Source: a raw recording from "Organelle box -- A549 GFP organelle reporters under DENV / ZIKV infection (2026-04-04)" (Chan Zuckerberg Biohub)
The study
Live human A549 lung adenocarcinoma cells, each well carrying one GFP-tagged organelle marker, were imaged in 3D every 6 hours on a spinning-disk confocal under three conditions: uninfected, Dengue virus or Zika virus. For this marker there is one well per condition, with nine fields each.

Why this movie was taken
It is one uninfected control field (well D4) of the PEX3 set, for comparison with the infected wells; nobody chose it for what it shows. Left panel: GFP-tagged PEX3, a peroxisome marker, as a maximum projection that may not span the whole cell depth, reduced in size, gamma 0.7, with fixed contrast; the brightest parts can saturate. Right panel: label-free phase of the same field, one plane, reconstructed from brightfield. No virus was added to this well, and no nuclear or membrane channel is shown. Five frames, at 0, 6, 12, 18 and 24 h after the first; 0.352 µm per pixel. Cells can move, divide or detach unseen between frames. Bleaching, drift and focus were not corrected, and fields of one well may overlap.

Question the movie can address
Without virus, what do the cells and their PEX3-GFP signal look like over 24 h, and does anything change in number, shape, position, brightness or distribution?

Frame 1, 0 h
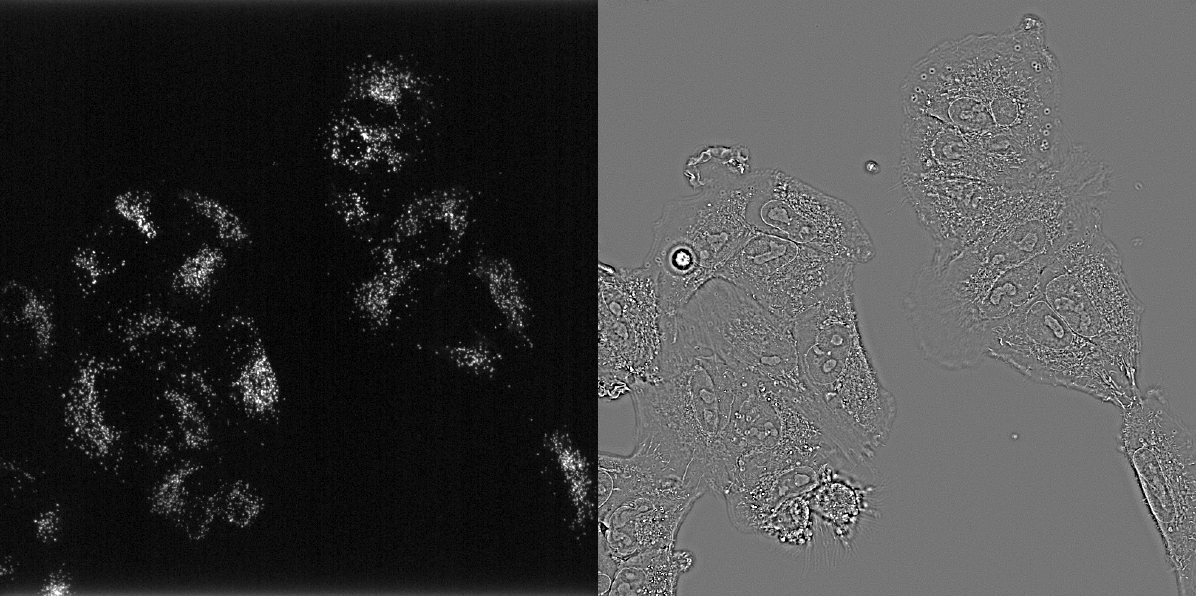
These A549 cells are resting as spread, adherent epithelial islands with open substrate around them, and their peroxisomes are numerous, separate organelles. PEX3 is a peroxisomal membrane protein; in other work it docks PEX19, which delivers newly made membrane proteins, so it helps build and maintain the organelle. Peroxisomes break down very-long-chain fatty acids, handle hydrogen peroxide and serve as a platform for antiviral MAVS signalling, and flaviviruses have been reported to reduce their number. This uninfected well shows how much the population varies without virus.

PEX3-GFP marks hundreds of puncta, with little diffuse signal between them, so most of the detectable tag appears to be on organelles. The puncta crowd around or to one side of the nucleus and thin out toward the flat lamellae, probably because microtubules and the thicker cell centre hold most of them there; one cell in the upper island has a ring of puncta around a dark, nucleus-sized gap. Cells differ in puncta density and brightness, which may reflect tag level, peroxisome number or cell thickness.

Phase shows intact nuclei with nucleoli and broad lamellae. At the lower edge of the left island, two compact, granular cells with fine retraction fibres still carry PEX3 puncta; they could be recently divided, or rounding up under stress.

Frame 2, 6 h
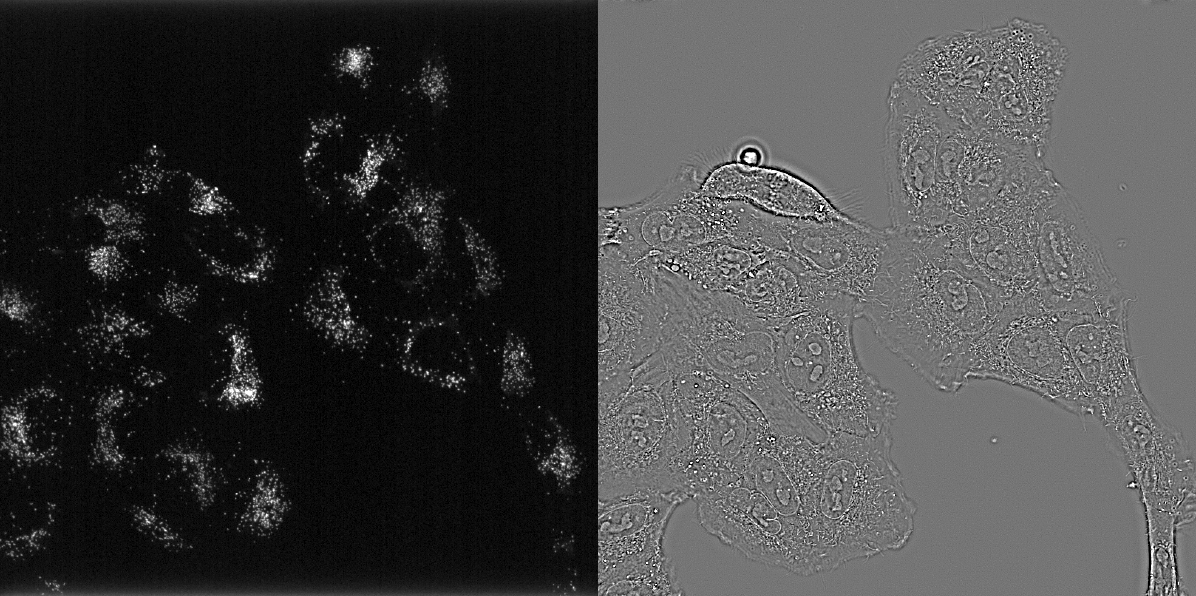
The uninfected cells are migrating and spreading, so their islands are merging: the neighbouring lamellae of the left and right islands now meet, and the lower end of the right island continues into the stretched cell that was barely attached to it. This is probably ordinary epithelial motility plus some growth, since one cell appears to be dividing.

That cell, compact and elongated with retraction fibres, now lies along the left island's upper edge. It shows no nuclear outline; a band of coarse material crosses its middle like a metaphase plate, and its peroxisomes sit in two clusters, one on each side, with almost none in the band and more at one end. In HEK293 and HeLa cells peroxisomes gather around the spindle poles at this stage, which shares them between daughters [PMC2633614]. Without a chromatin marker this stays a probable reading.

The two compact cells at the left island's lower edge are no longer seen. Flat cells with clear nuclei occupy that edge, which favours respreading, perhaps after division, although detachment and replacement remain possible.

Peroxisomes elsewhere stay discrete and of broadly similar brightness. In one probably identifiable cell at the left island's right edge, puncta stay on the same side of the nucleus but form a narrower column, perhaps through microtubule-based repositioning.

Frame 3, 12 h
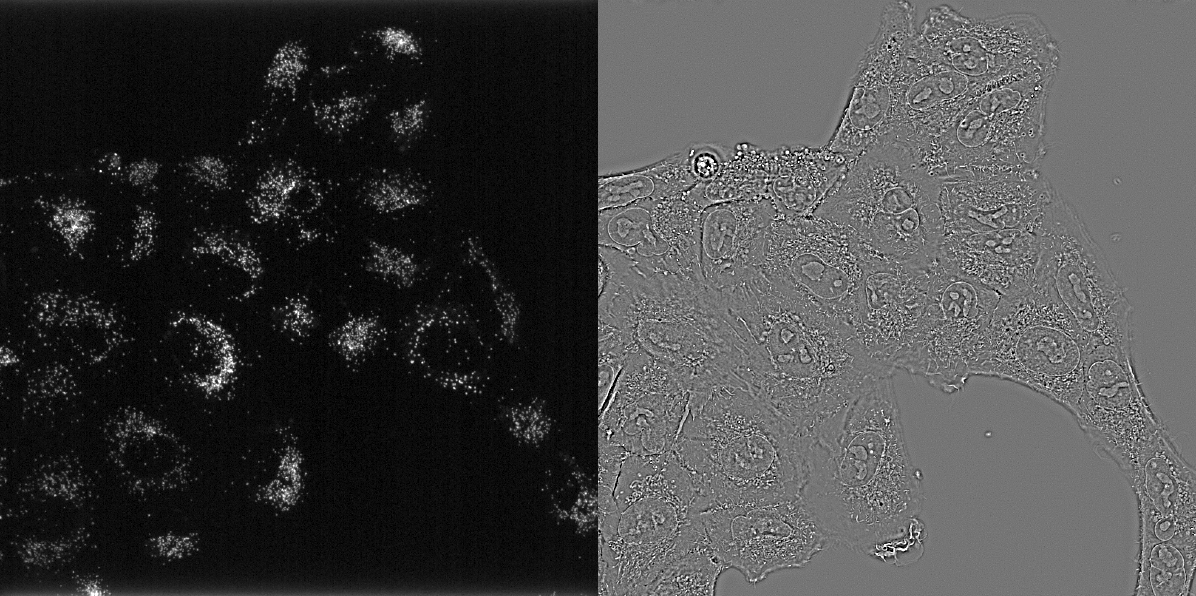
The uninfected cells have closed ranks into one sheet. The narrow bridge between the islands is now a broad band of nucleated cells, and cells also fill much of the cleft at the left island's lower margin. Motility and spreading probably drive this; division contributes too, though entry from outside the field could also explain much of the rise in nuclei and PEX3 clusters.

The compact, probably mitotic cell on the upper margin has been replaced in the same place by two adjoining, blebbing cells, each with its own nucleus and its own PEX3 cluster. They are most simply its daughters, now respreading, with each having inherited part of the peroxisome pool; the division itself fell between frames. A small rounded body still sits beside them. A crumpled fragment at the lower free edge has no evident PEX3 puncta, so it could be debris or a cell remnant.

Peroxisomes stay punctate, with no overall dimming. Near the former right edge of the left island, a bright crescent curves around the right side of a nucleus with three nucleoli. If this is the cell that held the column, which also had three, its peroxisomes have spread around the nucleus, so the earlier narrowing was reversible.

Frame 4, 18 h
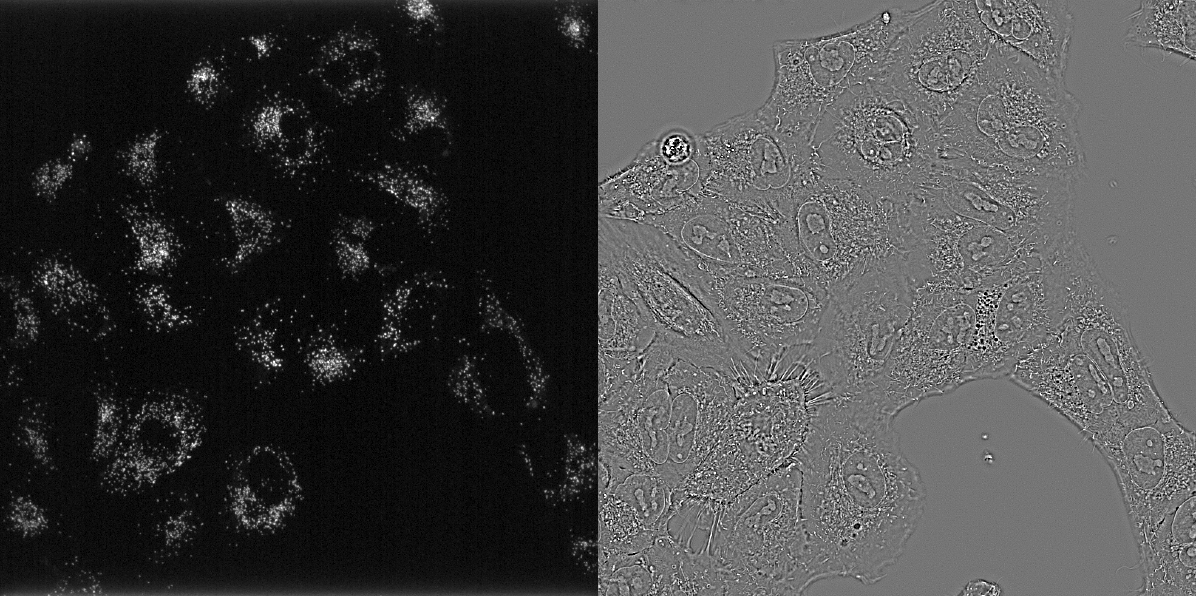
The uninfected sheet keeps reshaping by advancing into concave free edges. The notch between the former islands has filled with spread, nucleated cells, and the blebbed upper margin is now a smoother, outward-moving front of flat nucleated cells, so the probable daughters there have likely respread. The rounded body still on that edge holds PEX3 puncta but is under 10 µm across and persists between frames, which argues against mitosis and fits a dying cell or remnant.

One cell with two closely apposed nuclei, recognisable by them, has moved about 26 µm with its peroxisomes still massed on one side and a sparse arc opposite, so that polarity can survive migration. The cell bordering the lower gap has broadened its lamella, and its one-sided cluster has opened into an uneven ring.

Inside the sheet, a granular cell has pulled in on spiky retraction fibres. It shows no clear nuclear outline, but coarse clumps lie within a nucleus-sized, peroxisome-free space ringed by abundant PEX3 puncta; it is probably entering mitosis, though plain contraction is possible.

A new cluster of round vesicles, darker than the surrounding cytoplasm, packs the space between two nuclei above the lower gap, with a few in the gap-bordering cell. Peroxisomes remain discrete without clear overall dimming; the very bright crescent is no longer recognisable.

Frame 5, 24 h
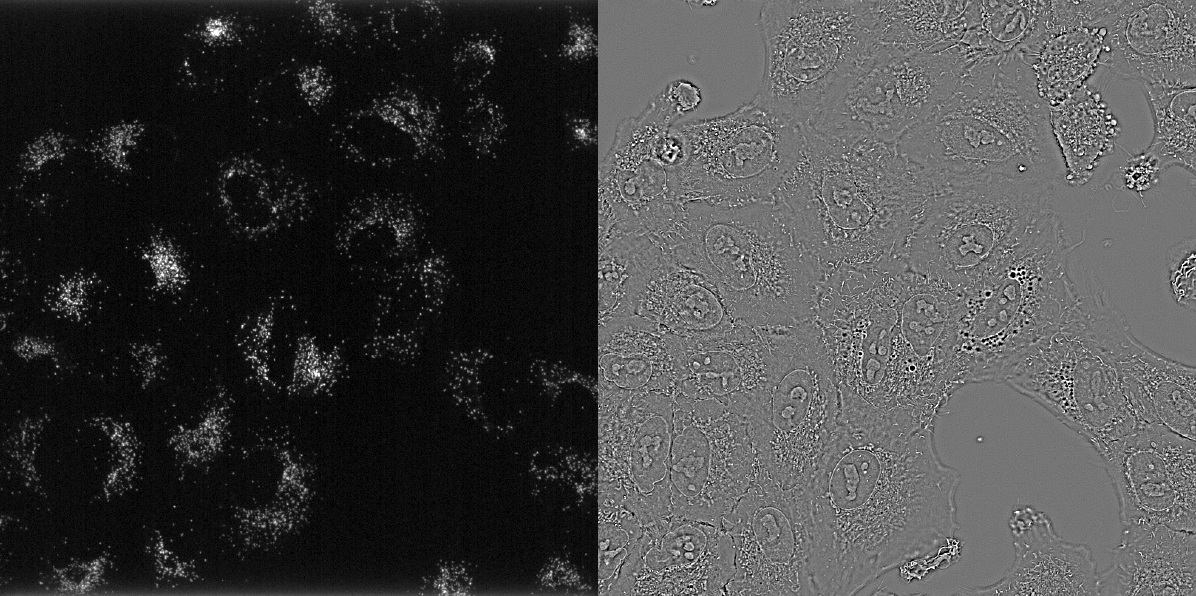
The uninfected sheet is still closing its gaps: the cell bordering the lower gap has extended its lamella, and cells now bridge much of the upper-right opening. That gap-bordering cell, recognisable by its nucleoli, has lost most of its ring: its peroxisomes again lie mainly on one side and below the nucleus, and its few vesicles are gone. The granular cell with retraction fibres has given way to flat, nucleated neighbours, so it may have divided, respread or moved.

The clearest new change is in adjoining cells above the lower gap. The vesicle cluster of 18 h is now many round vesicles, roughly 1–2 µm across, around several nuclei. They look darker than cytoplasm while dense nucleoli look bright, which favours fluid-filled endolysosomes or macropinosomes over lipid droplets, though one phase plane cannot settle it. Two of these cells probably keep their PEX3 column and dense cluster in place; in the most heavily filled one, the puncta have thinned and spread around the nucleus with the vesicles, perhaps crowded by them.

Two adjoining compact, blebbing cells at the upper right still hold puncta; they could be fresh daughters or stressed cells. Across 24 h PEX3 stays punctate and dims little, the brightest puncta by about a tenth. Vesiculation, blebbing and peroxisome rearrangement therefore cannot by themselves be attributed to virus.

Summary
Uninfected A549 cells behave as a motile, dividing epithelium: they spread, join neighbours and fill open substrate while keeping their peroxisomes as separate organelles. PEX3, which in other work recruits PEX19 to build the peroxisomal membrane, marks discrete puncta throughout.

Two islands (0 h) make contact by 6 h and form one sheet by 12 h. The sheet fills its upper notch by 18 h and narrows its lower and upper-right gaps by 24 h, taking cell cover from about half to about 85% of the field. Migration and spreading probably drive most of this. Division adds cells: at 6 h a compact cell has a probable metaphase plate between two PEX3 clusters, and at 12 h two nucleated, blebbing cells with one cluster each lie in its place.

Other compact cells with retraction fibres, at 0 and 18 h, are replaced by flat cells one frame later, so they may also be cells in or leaving mitosis. Peroxisomes otherwise crowd near nuclei as caps, crescents or rings, probably held by microtubules and the thicker cell centre. Vesicles cluster at 18 h and are abundant in several adjoining cells at 24 h, when two blebbing cells still hold PEX3 puncta.

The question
The movie answers it partly. All five frames show PEX3-GFP staying punctate and perinuclear, without a shift to diffuse signal. The brightest puncta fade by only about a tenth, which bleaching or focus could explain. Whole-field signal stays nearly flat while cell cover grows by at least half, so signal per covered area falls; in two probably followable cells the summed signal changes by only about a tenth. Nuclei and PEX3 clusters become more numerous, most clearly from 0 to 12 h, through division and perhaps entry into the field. Cell shape and position change throughout; vesiculation begins by 18 h and spreads by 24 h.

Peroxisome number per cell is not settled, because the projection may miss depth, bright puncta can saturate and few cells are traceable. One field cannot define the uninfected range or show any virus effect; that needs the other fields and the infected wells.

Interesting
1. Adjoining cells above the lower gap accumulate round vesicles (18–24 h). They are darker than cytoplasm, which favours fluid-filled endolysosomes or macropinosomes over lipid droplets, and may reflect shared local stress or common ancestry. The accumulation is clear; its identity and cause are unknown. Isolated vesicle-filled cells also occur in other uninfected fields. Test with a neutral-lipid dye, LAMP1, a fluid-phase tracer and hourly lineage tracking.

2. Peroxisome arrangement differs between neighbours and switches within cells: a probable column becomes a crescent (6–12 h), and a one-sided cluster opens into a ring (12–18 h) and becomes one-sided again (18–24 h) in a cell recognisable by its nucleoli. This could follow centrosome position, polarity or cell spreading. Test by imaging microtubules and centrosomes every few minutes, with and without nocodazole.

3. Peroxisomes appear to be split in two during division: clusters flank the probable metaphase plate at 6 h, unequally, and each probable daughter has one at 12 h. Spindle-pole clustering is known in HEK293 and HeLa cells [PMC2633614]. Confidence in this division is moderate to high; that the compact cells at 0, 18 and 24 h are also mitotic or newly divided is less certain. Test with a chromatin marker and imaging every few minutes.

